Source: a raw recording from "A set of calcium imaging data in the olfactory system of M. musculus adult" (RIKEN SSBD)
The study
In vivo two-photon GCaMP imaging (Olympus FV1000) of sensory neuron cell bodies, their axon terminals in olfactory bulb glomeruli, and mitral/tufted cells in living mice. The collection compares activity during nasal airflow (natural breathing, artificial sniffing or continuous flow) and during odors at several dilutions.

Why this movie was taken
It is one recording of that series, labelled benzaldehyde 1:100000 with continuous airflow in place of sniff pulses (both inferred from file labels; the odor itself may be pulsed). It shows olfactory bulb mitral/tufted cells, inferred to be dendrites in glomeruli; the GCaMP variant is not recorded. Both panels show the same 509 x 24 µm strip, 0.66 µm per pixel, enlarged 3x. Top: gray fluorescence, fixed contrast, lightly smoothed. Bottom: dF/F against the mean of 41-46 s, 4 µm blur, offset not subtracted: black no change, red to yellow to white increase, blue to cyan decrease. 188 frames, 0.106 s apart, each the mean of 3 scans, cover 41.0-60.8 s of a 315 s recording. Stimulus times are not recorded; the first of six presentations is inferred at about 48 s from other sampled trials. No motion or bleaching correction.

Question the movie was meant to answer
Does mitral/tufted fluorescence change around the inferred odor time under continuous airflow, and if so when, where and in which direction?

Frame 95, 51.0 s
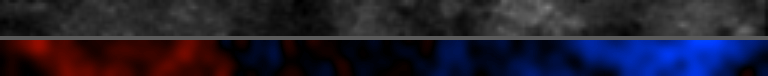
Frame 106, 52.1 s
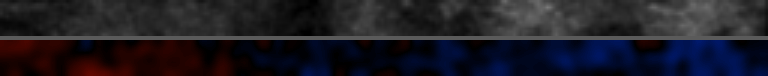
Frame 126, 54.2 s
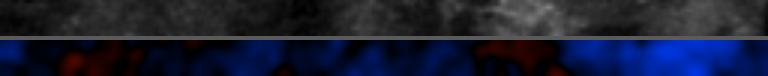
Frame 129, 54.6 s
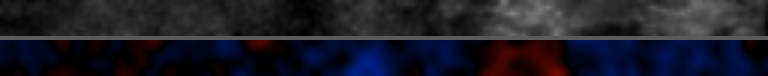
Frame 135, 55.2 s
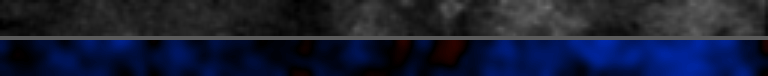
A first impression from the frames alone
Post-odor changes of opposite sign meet at one sharp, fixed border. At 54.2, 56.5, 56.8, 59.8 and 60.8 s the decrease in the outer territory stops at nearly the same line. At 56.5, 56.8 and 59.8 s a modest increase fills the inner patch up to it. The sign changes over roughly 5-10 µm, close to the 4 µm display blur, and the line does not follow the outer patch's resting brightness, since dim neuropil lies outside it. The 49.3 s excitation also steps near this line, perhaps slightly further into the inner patch. A smooth tilt or depth shift should give a graded change, so a reused border suggests two functional compartments, probably a glomerular boundary, and strengthens a neural reading of the dips. Movement could still mimic it if different structures abut there. It also leaves open whether the opposite signs reflect interglomerular inhibition or independent activity.

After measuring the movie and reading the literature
A fixed border separates two neighbouring olfactory bulb patches
In one recording, two neighbouring patches of mouse olfactory bulb brighten and dim separately across a line that was already there before the odor, and they show opposite changes no more often than chance predicts.

What could not be tested comes first: there is no glomerular label, no z-stack and no second presentation, so neither the anatomy nor the cause of the changes is shown. Everything below is one border in one movie.

Mitral and tufted cells send dendritic tufts into glomeruli, and each glomerulus receives one type of sensory input (established knowledge). Neighbouring patches can therefore act as separate units. The first reader saw post-odor changes of opposite sign meeting at one line and inferred two functional compartments.

The line is real. In 31 of 79 post-odor frames with a clear inner/outer difference, step fits centre on 376.7 µm with a spread of 4.5 µm, and a step describes the late profile better than a ramp. The same fit at other positions mostly finds few frames or a wandering edge, though one near 150 µm is just as stable. The signs are opposite at four of the five times the reader named.

The border is not made by the odor. Before it, correlation across a 16 µm gap already drops to 0.30 near 374 µm. A regression places it at 373.8 µm before and 377.8 µm after, with overlapping intervals. It matches a fall in resting brightness at the inner patch's edge. Against a single sharp line, the later dip is shallower and split, 0.63 at 376 and 0.57 at 388 µm, and blur prevents knowing the true width.

The opposite signs need no interaction. They occur in 11 of 79 late frames, in five bouts; shifting one trace against the other gives 11.7 frames and 6.0 bouts. Correlation is zero before and +0.24 after, and no lag is significantly negative. A moderate suppressive coupling would probably have shown, a weak one would not. The contrast arises because the outer patch lies below its 41-46 s level in 75 of 79 late frames while the inner patch keeps fluctuating. Another patch, at 225-260 µm, was already low before the response, so even the outer deficit is not securely odor-caused.

Motion terms explain 21-33% of variance, more than chance, but removing them leaves the border. Texture is preserved while outer contrast scales to 0.80, which argues against a depth change without excluding it.

Two adjacent glomeruli with mostly separate activity is the simplest inference. Glomeruli with their own resting activity are known (PMC13116878), and suppressed mitral/tufted glomeruli are too (PMC11908152; PMC8059884). The probable source paper could not be read. The finding is sound but ordinary.

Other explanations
1. Interglomerular inhibition (inner rise drives outer dip). Predicts excess opposite-sign frames and negative correlation, perhaps delayed. Found 11 frames against 11.7 by chance, 5 bouts against 6.0, zero-lag r +0.24, lagged minimum -0.24 at +0.64 s (within null). Power check: adding an outer dip of 0.4 times the inner rise would bring post r to -0.28, but 0.2 times only to -0.02. So strong coupling is unlikely and weak coupling is not excluded. About 8%.

2. Lateral motion. Estimated shifts are 0.2-0.4 µm SD in x; a known 1 µm shift is recovered as 0.98; a simulated 1 µm shift mostly changes the profile by 0-3% with mixed sign. Against my reading: motion terms explain 21-33% of variance (8% by chance), though these estimates can absorb calcium change. Crossing survives regression (374.5 pre, 379.1 post). Sole cause about 3%.

3. Depth shift or tilt. Fine texture is preserved (base-late correlation 0.993 inner, 0.983 outer); texture gain 1.04 inner, 0.80 outer. A depth shift where different structures abut is not excluded without a z-stack. About 7%.

4. Noise, averaging, blur or display. Three-scan averaging and the 4 µm blur create neighbour correlation and set a minimum edge width, so the true width is unresolved; they act equally everywhere and should not open a gap at one place. The decoded and gray panels share the same raw data, so their agreement (373.8 pre; 377.8 and 379.8 post) is not independent; the gray pre-odor transition is ill-defined (351-376 µm). The 41-46 s baseline does define the zero and therefore the signs: after subtracting each patch's own late median, only 34% of post frames are opposite (54% pre). As cause of the border about 3%; as cause of the sign contrast, substantial, since the outer offset is relative to that short excerpt.

5. Bleaching, indicator undershoot, adaptation or post-excitatory suppression behind the outer offset: not separable. Left patch mean gain also fell to 0.95; bleaching alone should not spare the inner patch.

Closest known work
Nearest opened: PMC13116878 (passages read), awake mice, Twitch-2B. Same: resting activity specific to each glomerulus and similar within one, with ongoing fluctuations in active glomeruli. Differs: ratio maps, no border measure, no post-odor signs. What is left as new is only this example and its measured border position, not a new principle.

PMC11908152 (passages read): mitral/tufted glomeruli excited or suppressed by one odor, benzaldehyde included. Differs: odor-period amplitudes.

PMC8059884 (passages read): mitral/tufted suppression below baseline usually accompanied by reduced glutamate signal, little evidence for lateral inhibition as its cause. Differs: no border measure.

PMC3610170 (passages read): two-photon odor responses demarcate single mitral/tufted glomeruli. Differs: evoked, not ongoing, activity.

PMC3578271 (not opened; abstract): responding juxtaglomerular cells cluster around the matching glomerulus. Different cells.

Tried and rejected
Smooth ramp (R2 0.813 against 0.988 for a step). Rigid lateral motion as sole cause. Post-odor-only border (present before odor). Antagonism: coincidences at chance and no significant lagged anticorrelation; weak coupling not excluded. Uniqueness of this border: rejected, since 150-154 and 276 µm also give correlation dips (post 0.43 and 0.18) deeper than 375 µm. Border shift after odor (373.8 to 377.8 µm): intervals overlap, not claimed. Gradient peak as border test: peaks at 373.8 and 374.5 µm but only 1.7-2.1 times the median, not relied on. My first draft said the correlation gap was the same in both epochs; that was wrong, it is shallower after odor.

